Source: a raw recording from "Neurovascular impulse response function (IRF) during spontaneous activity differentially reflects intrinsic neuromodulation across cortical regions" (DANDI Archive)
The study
The authors use widefield imaging of dorsal cortex in awake, head-fixed mice to ask whether the coupling between spontaneous neuronal activity and haemodynamics depends on neuromodulators (norepinephrine, acetylcholine). Pupil, whisking and body movement track arousal.

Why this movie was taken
It is one of many resting-state recordings, not chosen for an event; no stimulus. Female Thy1-jRGECO1a mouse with GRAB-ACh, windows over both hemispheres, anterior up (the picture may be rotated or mirrored). Same field in three panels: left, population neuronal calcium (jRGECO1a); middle, acetylcholine (GRAB-ACh); right, total haemoglobin (blood volume). Grey shows change from each pixel's clip median, brighter is more; black is outside the exposed cortex. 181 frames, 0.3 s apart, 0-54 s of a longer run. Acetylcholine and haemoglobin have every second frame interpolated. Fluorescence was corrected for haemoglobin absorption, but vessel artefacts can remain; motion and bleaching were not corrected. Single cells are not resolved; spatial scale not recorded. Pupil (% of eye diameter, 2 s means; recording median 72) peaked at 78 at 10-12 s, fell to 49 at 34-36 s, and reached 77 at 44-48 s.

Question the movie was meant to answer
How do spontaneous calcium, acetylcholine and blood volume vary over space and time, and how do they relate to each other and to arousal?

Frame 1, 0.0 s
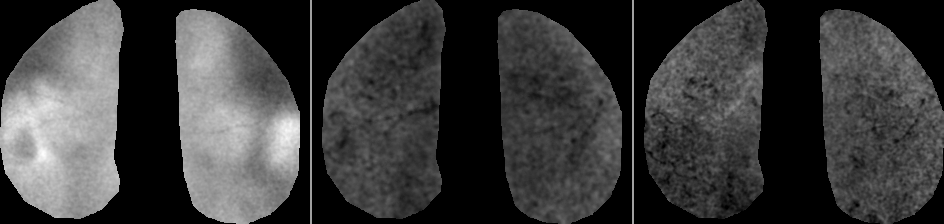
The dorsal cortex of this awake mouse is active without any stimulus, and its two hemispheres are in partly matching states. In Thy1-jRGECO1a mice the calcium signal comes mainly from pyramidal neurons, pooled here over many cell bodies, dendrites and axons. GRAB-ACh reports extracellular acetylcholine, which cortex receives largely from basal forebrain axons whose firing rises with arousal. Total haemoglobin reports blood volume: in other work, active neurons and their neighbours make arterioles dilate, so blood volume follows activity by about a second, while neuromodulators can also act on vessels directly. The recording asks how these three signals move together as arousal, read from the pupil, rises and falls.

Now most of the dorsal cortex is somewhat above its usual calcium level. Pyramidal populations in lateral, mid-to-posterior cortex on both sides, probably including whisker somatosensory areas, are the most active, while only anterolateral cortex is below usual. The left active zone surrounds a less active island, so the mirror symmetry, probably supported by callosal and shared thalamic input, is incomplete. Acetylcholine is low and nearly even, without matching patches, as expected of a diffuse modulator. Blood volume is also mostly low, lowest in left posterior cortex, and does not copy the calcium map; a vascular delay could explain this, but one frame cannot show it.

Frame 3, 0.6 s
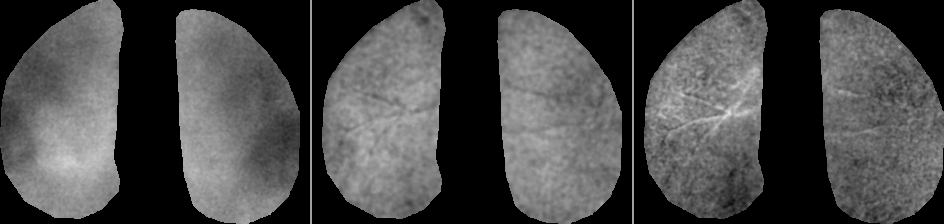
The lateral pyramidal populations fall quiet within about half a second, while acetylcholine rises across the whole dorsal cortex. Calcium in the active lateral zones on both sides drops from above its usual level to below it, leaving posteromedial cortex relatively active, more clearly on the left. The decline is fast and roughly mirrored, so the hemispheres probably share a drop in callosal or thalamic drive; the indicator's half-decay, 0.11 to 0.18 s in Thy1-jRGECO1a lines (PMC6181368), is short enough to follow it. The GRAB-ACh rise is broad and does not follow the calcium map. Whisking and body movement are above their medians in these two seconds, although the pupil is small at 58%. Cholinergic axons across dorsal cortex become active with whisker movements (PMC10238096), so release linked to a movement is plausible, but blood volume is rising too and may contribute.

Blood volume climbs modestly, most clearly along branching surface vessels in left mid-cortex and faintly on the right, while left posterior cortex stays low. Pial vessels may be filling, after earlier activity or with the movement. The same vessels look dark in the acetylcholine signal, so those lines are probably residual haemoglobin absorption, not local acetylcholine loss.

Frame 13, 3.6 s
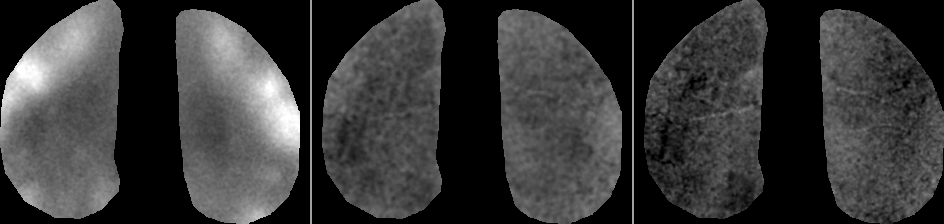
A matched pair of posteromedial populations flashes as acetylcholine and blood volume surge together, and a lateral wave of pyramidal activity then builds. Calcium is weak and patchy until 1.5 s. At 1.8 s one small focus on each side, probably in posterior parietal or neighbouring visual cortex, jumps to 5–6% above usual, and it has mostly faded by 2.1 s. Activity then strengthens along the lateral edges, first and most on the left, and covers both anterolateral margins by 3.6 s, leaving medial cortex low. This near-symmetry suggests shared callosal or thalamic drive, possibly involving orofacial sensorimotor areas in the later wave.

Blood volume peaks at 1.2–1.5 s, strongest along medial left vessels rather than in the earlier active lateral zones, so local neurovascular coupling alone does not explain it. Fidgets raise blood volume in other awake mice (PMC8802326), and movement was raised during the first two seconds. Any vascular response to the new calcium wave is not yet visible.

GRAB-ACh peaks at about 1.8 s, just after blood volume, with vessels now bright instead of dark, so residual haemoglobin could contribute. Both signals are below usual by 3 s, when movement is below its median.

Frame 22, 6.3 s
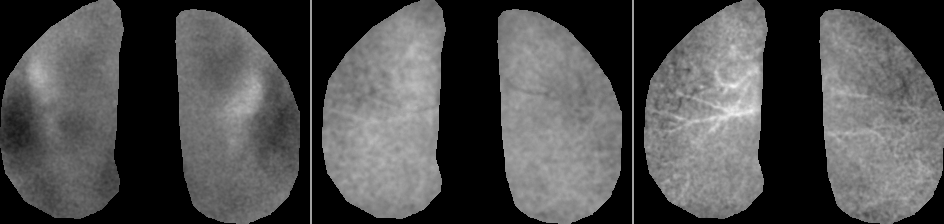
Pyramidal activity does not persist in one zone; it passes between areas within fractions of a second, often but not always mirrored in the two hemispheres. Lateral and anterolateral populations fall 4–5% below their usual calcium by 4.2 s, and a far-lateral patch then recovers on the right by 4.8 s. At 5.4 s left lateral and mid-cortex is active while the right stays quiet. Posteromedial cortex becomes active on both sides at 5.7 s, strongest on the left. By 6.0 s weaker paired anterolateral foci remain, which lie more medially at 6.3 s beside quiet lateral cortex. Shared thalamic or callosal drive probably alternates sensorimotor networks, with local activity breaking the symmetry; a continuous travelling wave is not established, and 0.3 s sampling may hide a faster rhythm.

GRAB-ACh rises broadly by about 2% between 5.4 and 6.0 s, with the posteromedial activity and before the blood-volume surge, so haemoglobin residue explains this rise less easily and acetylcholine release becomes more plausible.

Blood volume begins to surge between 6.0 and 6.6 s in left medial vessels, again away from the strongest calcium. This tree converges at the midline, so it may include veins draining to the sagittal sinus. Its lines brighten without dark flanks, which argues against a simple sideways shift of the brain.

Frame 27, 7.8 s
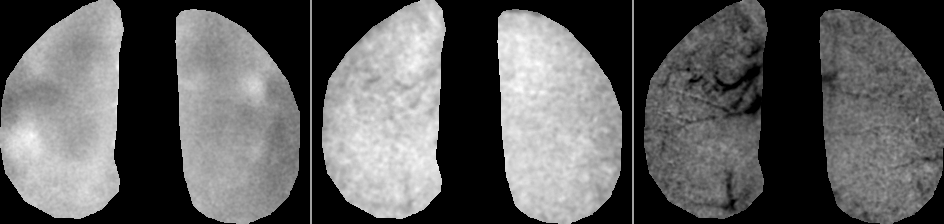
The pyramidal cortex shifts from local lateral activity to a much broader active state, and acetylcholine rises with it. Calcium returns at both anterolateral margins at 6.9 s, reaches lateral foci by 7.2 s, then jumps by 7.5 s across posterior and medial cortex, most strongly on the left. By 7.8 s it eases, but much of the cortex stays elevated. Whisking is the strongest so far, body movement is above its median and the pupil has begun to widen, so a movement-linked rise in arousal probably drives so broad a change.

GRAB-ACh becomes bright almost everywhere by 7.8 s. Its vessels follow blood volume, bright and then faintly dark, while the tissue rises as blood volume falls. The residual vessel artefact therefore cannot easily explain the rise, and diffuse basal forebrain release is likelier.

Blood volume peaks at 6.6 s, and the medial vessels swing well below usual by 7.8 s. That is fast for neurovascular dilation and recovery. In other mice the large midline draining veins lose haemoglobin quickly as locomotion starts (PMC11931294), so movement-linked venous emptying is plausible, though these vessels are not identified as veins. Any dilation following the broad calcium rise is not yet visible.

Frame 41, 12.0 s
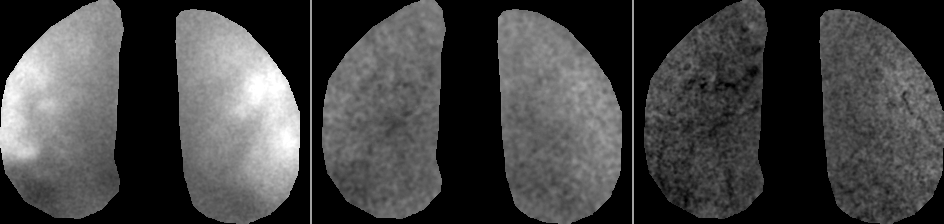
Acetylcholine stays high for about three seconds of continued movement and then falls, while pyramidal activity reorganises into strong, paired lateral zones. GRAB-ACh dips slightly at 8.4 s, peaks at 10.2 s, and is just below usual by 12.0 s, although the pupil peaks at 10–12 s. In other work cholinergic axon activity precedes pupil dilation (PMC5105162), so falling basal forebrain release could lead the pupil.

The left posterolateral calcium focus strengthens to a peak at 9.0 s, collapses by 9.3 s and partly returns with broad activity on both sides at 9.6–9.9 s. Calcium then alternates between broad and lateral patterns and strengthens at the lateral margins by 12.0 s, leaving posterior cortex low. Strong calcium therefore does not require high acetylcholine; sensorimotor input, perhaps orofacial, is possible.

Left posterolateral tissue gains blood volume from 8.4 to 10.2 s while the rest falls, about a second behind its calcium focus, which supports local neurovascular coupling. GRAB-ACh forms a matching patch from 8.4 s but not at 7.8 s, when calcium was already high, so haemoglobin residue or slower local release fits better than optical crosstalk. The medial vessels are lowest around 9.0–9.6 s and only partly recovered by 11.4 s. Whisking and body movement stay raised throughout, so sustained venous emptying or constriction is likelier than a brief artefact.

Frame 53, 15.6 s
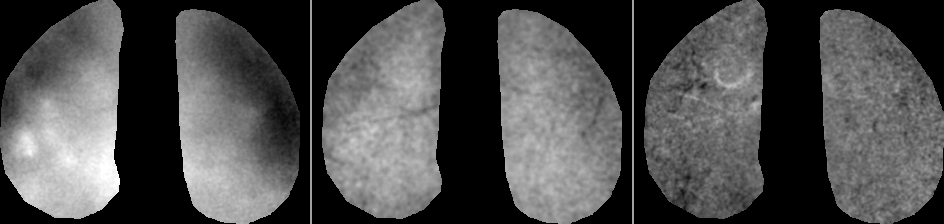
The pyramidal cortex hands activity from lateral sensorimotor zones to posteromedial cortex. The strong lateral calcium collapses on the right by 12.6 s and on the left by 12.9 s, leaving brief far-lateral patches at 13.5–13.8 s; paired anteromedial foci then peak at 15.0 s with lateral activity, strongest on the left. By 15.6 s the anterolateral margins are well below usual while posterior and medial cortex is high, probably including retrosplenial and visual areas. The switch takes one 0.3 s step on both sides, so shared thalamic or callosal drive is likely.

Blood volume rises in right lateral cortex at 12.6–13.2 s, about a second after its strong calcium, which again fits local neurovascular coupling. A curved vessel over the left anteromedial focus brightens at 15.6 s; dilation is possible, but it was dark at 12.6 s, so spontaneous vascular swings or movement remain alternatives.

GRAB-ACh partly recovers by 13.2 s and dips at 14.4–15.0 s. It then rises broadly by almost 2% at 15.6 s, together with the posteromedial shift, while blood volume changes little. Vessels flip from bright to dark in this signal, so haemoglobin residue may contribute.

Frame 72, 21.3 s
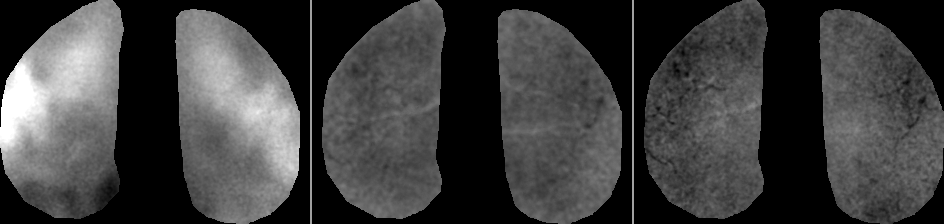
The pyramidal cortex swings between posteromedial and lateral or anterior activity, and acetylcholine pulses with a posteromedial burst. Posterior calcium, high at 15.6 s, is below usual on both sides by 16.5 s and lowest at 16.8 s; paired far-lateral patches are active at 17.4 s and quiet by 18.6 s. At 19.2 s posteromedial cortex bursts on both sides, about 3–4% above usual, while anterolateral cortex is deeply quiet, and it subsides by 19.5 s. A right far-lateral focus leads from 19.8 s, both lateral and anterior cortices are active at 20.7 s, and they return strongly at 21.3 s, most on the left. Shared drive probably recruits both sides, with uneven local timing.

GRAB-ACh falls until 18.6 s and rises by almost 2% with the 19.2 s burst, when body movement is above its median; it is low again at 21.3 s despite strong lateral calcium. Acetylcholine therefore goes with the posteromedial state here, not with strong calcium in general. Blood volume rises too, but vessels darken in GRAB-ACh as tissue brightens, so simple residual absorption does not explain the pulse.

Blood volume peaks at 19.8 s, mainly in mid and posterior tissue, about 0.6 s after the burst, which suits a local response or a movement-linked swing. No clear rise followed the 15.6 s activity, and the curved vessel's brightening is gone by 16.5 s, making sustained dilation unlikely there.

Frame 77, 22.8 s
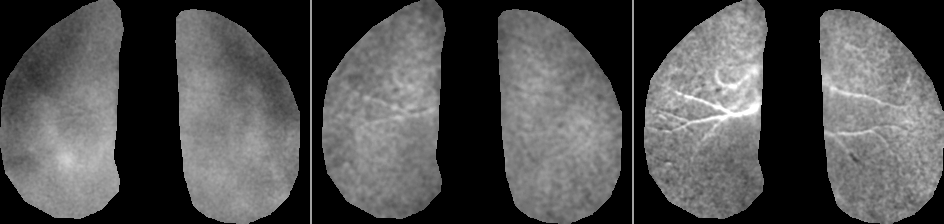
The lateral sensorimotor burst ends within about a second, and blood volume and acetylcholine surge on both sides during the strongest whisking of the clip. Left lateral pyramidal populations extend activity into posterolateral cortex at 21.6 s, then fall well below usual by 22.2 s. A brief right posterolateral focus at 22.5 s has no left partner, so local input or recurrent excitation probably adds to shared drive. By 22.8 s calcium is more even, with anterolateral margins still low.

Blood volume starts rising around 21.9 s and is still climbing at 22.8 s, about 1.5 s after strong calcium. The delay fits neurovascular coupling, and anterior tissue rises, but the strongest increase is again in medial vessels. Body movement is also well above its median from 22 s, and movements raise blood volume in other awake mice (PMC8802326), so a movement-linked swing fits at least as well. Differently oriented vessels, including the curved one, brighten together without dark flanks, which argues against simple brain shift.

GRAB-ACh rises broadly alongside blood volume, while its vessels turn from dark to bright. Release with the movement is plausible, but haemoglobin residue cannot be separated from it here.

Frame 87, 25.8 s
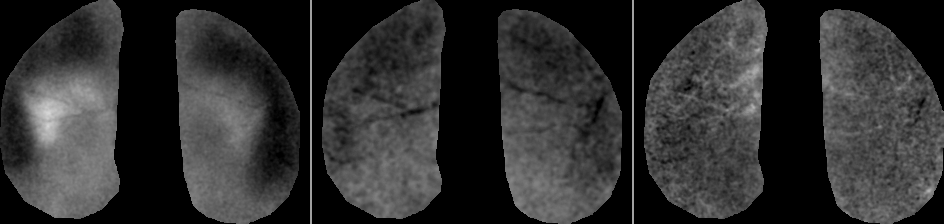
The pyramidal cortex moves from a quiet interval into larger, rapidly alternating regional activity as acetylcholine and blood volume fall. Paired anterolateral foci appear at 23.7 s; the right one lies more medially at 24.3 s as the left weakens. Left anterolateral cortex falls deeply silent at 24.9 s, and by 25.2–25.5 s far-lateral left, anteromedial and posterior populations are active. At 25.8 s this pattern inverts: an arc of mid-lateral cortex, probably somatosensory, is active on both sides, strongest on the left, while the surrounding lateral and anterior cortex is quiet. Such swings probably reflect shared thalamic and callosal drive alternating between networks; low arousal may enlarge them, since the pupil is down to 53% and movement is below its median from 24 s.

GRAB-ACh peaks around 23.4–23.7 s and is low by 25.8 s, most so anteriorly, even though posterior calcium is strong at 25.5 s. Blood volume falls with it, and the vessels turn dark in GRAB-ACh, so haemoglobin residue may exaggerate the decline.

The curved and left medial vessels stay bright to 25.2 s, after surrounding tissue has dimmed. Delayed venous drainage could explain this. No blood-volume response to the latest calcium burst is visible yet.

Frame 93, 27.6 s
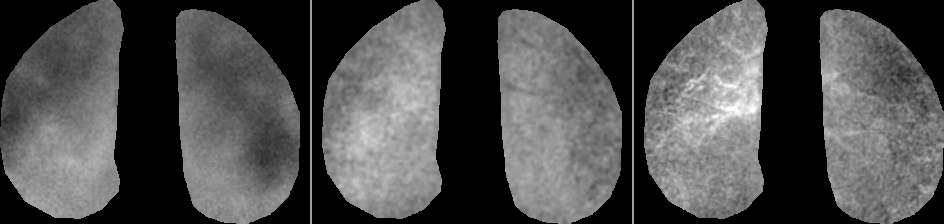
The two hemispheres' pyramidal populations fall out of step, then settle into a more even state as acetylcholine recovers. The left mid-lateral burst persists to 26.1 s, while a right far-lateral focus begins and becomes intense by 26.4 s. It collapses by 26.7 s, and at 27.0 s about half of the exposed cortex, including most right lateral and both anterolateral areas, is deeply suppressed while a left far-lateral to posterolateral focus peaks. The left focus lies behind the mirror point of the right one, so these may be different areas rather than one delayed pair. Shared drive alone does not explain the mismatch; local recurrent excitation followed by a down-state-like silence probably contributes, though 0.3 s sampling may hide faster exchanges. By 27.6 s these extremes have subsided, leaving posterior and medial cortex relatively active.

GRAB-ACh stays low until about 26.7 s, then rises broadly. Blood volume was already climbing, so simple haemoglobin residue is unlikely. A right far-lateral GRAB-ACh patch matches the calcium focus at 26.4 s, is mostly gone at 27.0 s and has no local blood-volume change, so optical crosstalk or very brief local release explains it better than haemoglobin.

Left medial vessels and nearby tissue fill by 27.6 s, compatible with delayed coupling to the left burst, but body movement is also above its median, so a movement-linked swing is possible. The right focus has no clear local response yet.

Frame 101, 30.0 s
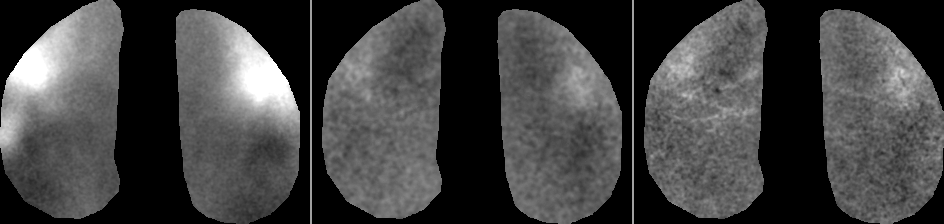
The two hemispheres fall back into step, and repeated anterolateral bursts are followed by a clear local blood-volume response. At 27.9 s pyramidal activity is stronger laterally on the right, but paired anterolateral foci are already present and are intense from 28.8 to 29.4 s, as posterolateral cortex falls deeply quiet on both sides. The foci weaken by 29.7 s, then return larger at 30.0 s. Shared thalamic or callosal drive probably aligns them, with local recurrent excitation amplifying each burst; low arousal may favour such swings, since the pupil is steady at only 53%.

Blood volume drains from the medial vessels, yet tissue patches appear over both foci between 29.4 and 30.0 s, roughly a second after they intensify. That place and delay support neurovascular coupling.

GRAB-ACh falls broadly but also gains matching patches over both foci from 28.8 s, as calcium intensifies and before blood volume rises there. Haemoglobin residue therefore does not easily explain their onset, and optical crosstalk or local release is likelier; residue may add as the blood-volume patches grow.

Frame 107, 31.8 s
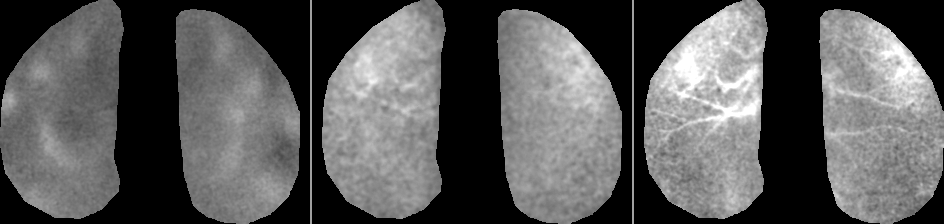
Pyramidal activity alternates between neighbouring areas and then settles into a nearly even state as acetylcholine and blood volume surge together. The paired anterolateral foci give way to far-lateral foci at 30.3 s, strongest on the right, and return intensely at 30.6 s. They collapse by 30.9 s, leaving right lateral cortex deeply quiet. Weaker anterolateral activity at 31.2–31.5 s fades to small patches. Alternation this fast suggests recurrent excitation and silence between connected networks, though 0.3 s sampling may hide a faster rhythm.

GRAB-ACh rises broadly from about 30.6 s with tissue blood volume, while whisking and body movement are above their medians. Movement-linked release is plausible, but haemoglobin residue could contribute. The GRAB-ACh patches over the anterolateral foci are strongest at 30.6 s and persist to 31.8 s, after calcium has faded to about 1% above usual. They now parallel the blood-volume patches, so haemoglobin residue or slow local release fits this phase better than crosstalk.

Blood volume keeps growing over the anterolateral foci, extending the local coupling. Medial vessels on both sides fill most by 31.8 s, mainly on the left. Tissue before vessels fits local dilation then venous outflow, but a wider, movement-linked vascular swing remains possible.

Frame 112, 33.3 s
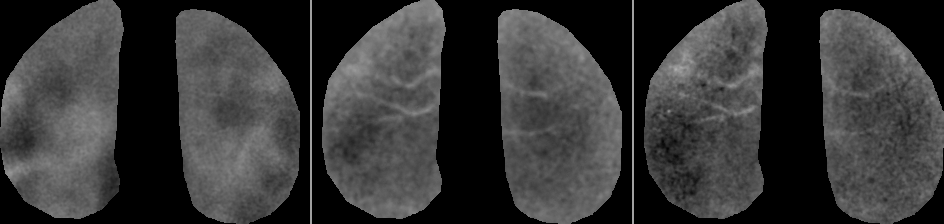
Pyramidal populations return from an even state to paired bursts at the lateral margins, while blood volume and then acetylcholine fall. Left anterolateral and right far-lateral cortex activate at 32.4 s, mostly subside by 32.7 s as anteromedial cortex goes deeply quiet, especially on the right, and fire again at 33.0 s before collapsing at 33.3 s. Burst and silence about 0.6 s apart suggest slow, synchronised activity, probably favoured by low arousal with the pupil at 56%, although this sampling could alias a faster rhythm.

GRAB-ACh is at its local peak, well above usual, when bursting resumes at 32.4 s, so acetylcholine at this level does not prevent bursts. It falls from about 32.7 s, after blood volume, but both become lowest in left posterolateral cortex, so haemoglobin residue may exaggerate the drop.

Finer vessel branches and surrounding tissue lose blood volume first; the left anterolateral patch outlasts them, supporting a local response to the earlier bursts. No response to the new bursts is visible yet.

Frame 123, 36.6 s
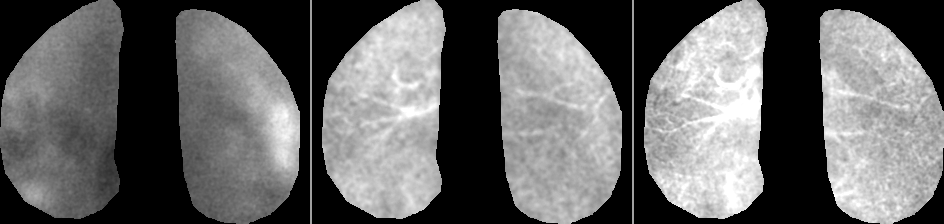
Near the pupil minimum (34–36 s), the pyramidal cortex alternates between paired bursts and its most widespread silence so far, then acetylcholine and blood volume swing from deep lows to highs. Mid-lateral cortex is deeply quiet at 33.6 s. Anterolateral margins activate on both sides at 33.9 s, fall quiet at 34.2 s and burst strongly at 34.5 s while neighbouring far-lateral cortex is deeply silent. At 34.8 s more than half of the exposed cortex is well below usual. This suggests shared drive plus alternating recurrent excitation and down-state-like silence. Right far-lateral cortex then fires almost alone at 36.0 s, stops at 36.3 s and fires again at 36.6 s, so local excitation probably dominates there.

GRAB-ACh is lowest of the movie so far at 34.8 s, then rises broadly by about 6% in 1.8 s. Whisking is above its median, so renewed basal forebrain release is plausible, but blood volume rises alongside it, so haemoglobin residue may contribute.

Blood volume first gains a right anterolateral patch around 34.8 s, about a second after the margins activated, supporting local coupling. Medial vessels then flip from below usual to bright by 35.4 s, and filling spreads across anterior, middle and posterior cortex alike. This exceeds the calcium foci, so a wider vascular swing, linked to movement or neuromodulation, is likely.

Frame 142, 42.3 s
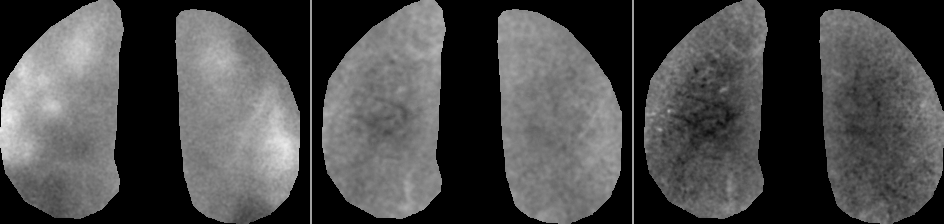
Acetylcholine surges across both hemispheres as arousal recovers, and pyramidal activity settles into a broadly raised state before lateral bursts return. GRAB-ACh falls with blood volume by 37.5 s, then climbs to its highest level, about 4% above usual, at 39.6 s, while blood volume stays moderate and medial vessels are dark. The pupil is already widening, 54% at 36–38 s and 65% at 38–40 s, and whisking is above its median, so diffuse basal forebrain release with returning arousal is likely.

Pyramidal activity shifts from right far-lateral cortex to posterior and medial cortex on both sides at 37.5 s, strongest in left posterolateral cortex, while anterolateral cortex is quiet. The left focus peaks again at 39.0–39.6 s. Calcium is nearly even but raised at 40.5 s. Right lateral cortex bursts at 41.1 s with acetylcholine still high, and paired lateral activity follows at 42.0–42.3 s as acetylcholine returns to near usual.

Left posterolateral blood volume is raised from 38.4 s, about a second after the focus appears, and stays so to 40.2 s, consistent with local coupling. A GRAB-ACh patch sits over the same tissue at 38.4–39.6 s, so haemoglobin residue, crosstalk or local release may add to the broad surge there. Medial vessels are deeply dark at 40.2 s, bright at 41.4 s and back near usual by 42.0 s, with no matching calcium; so brief a flip favours a venous swing or movement over local dilation.

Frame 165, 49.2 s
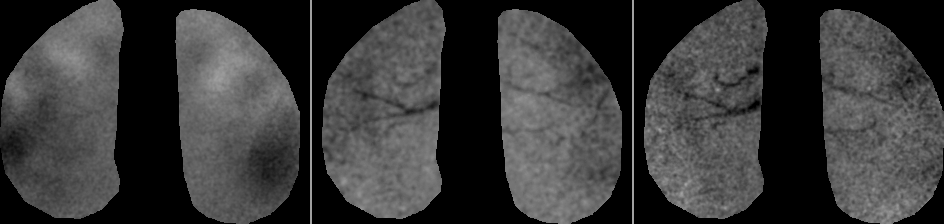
Pyramidal populations keep swinging between bursts and silence even at the 44–48 s pupil peak, so large swings do not require low arousal. A left posterolateral focus persists to 43.2 s; activity fragments by 43.5 s, leaving a narrow right lateral band beside quiet far-lateral cortex. Calcium is broadly low from 43.8 to 45.6 s, most deeply in right lateral cortex. Left-biased posteromedial activity at 45.9 s and paired lateral foci at 46.5 s interrupt it, before anterior and lateral cortex falls deeply silent on both sides at 47.7 s. Right-biased lateral foci appear from 48.0 to 48.9 s; by 49.2 s weaker paired anterior activity remains and posterolateral cortex is quiet on both sides.

GRAB-ACh falls below usual by 43.2 s and stays there while the pupil is largest, returning only briefly to usual near 46.2 and 48.0 s. Movement is at or near its median. A wide pupil therefore does not mean high acetylcholine at that moment; a slow pupil, or noradrenaline, could sustain it.

Blood volume is lowest at 43.2 s, then returns to about usual, slightly above in left anteromedial and mid-cortex at 45.0–45.6 s. This rise is small and follows widespread calcium changes, so local coupling is not shown. Medial vessels are dark from 46.2 to 49.2 s while posterior tissue stays near usual; with little movement, arousal-related constriction or venous emptying is possible.

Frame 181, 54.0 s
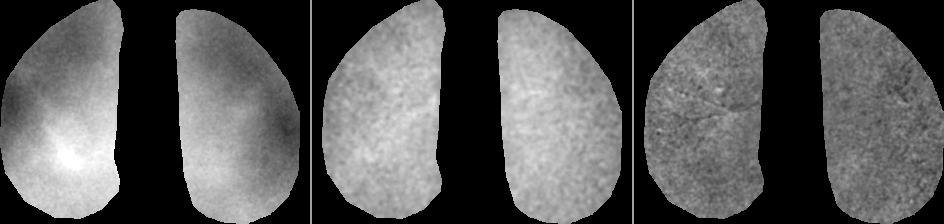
The pyramidal cortex passes from widespread silence through lateral bursts into a broad posteromedial state as acetylcholine surges. Paired anterior foci at 49.5 s fade, left far-lateral populations go quiet by 50.1 s, and at 50.7 and 51.3 s most of both hemispheres is suppressed, sparing posterior margins at first. Lateral activity returns at 51.6 s and shifts among lateral areas until 53.1 s. By 54.0 s posterior and medial cortex is active on both sides, strongest in left posterior cortex, while far-lateral and anterior populations are near or below usual.

GRAB-ACh stays low to moderate until 53.4 s, then rises nearly everywhere, about 2% above usual by 54.0 s, without a matching blood-volume rise, so diffuse basal forebrain release is likely. As at 7.8 s, acetylcholine rises with a posterior and medial calcium state. Body movement is only slightly above its median in the last two seconds and whisking is not raised, so a large movement is not needed for this pairing.

Blood volume rises over right anterolateral tissue by 50.4–51.0 s, about a second after its 49.5 s focus, while left anterior tissue gains little; right posterolateral tissue loses blood volume by 51.6 s, after its silence. Both fit delayed coupling, although GRAB-ACh darkens there too, probably partly haemoglobin residue. The clip ends before any vascular response to the final activity.

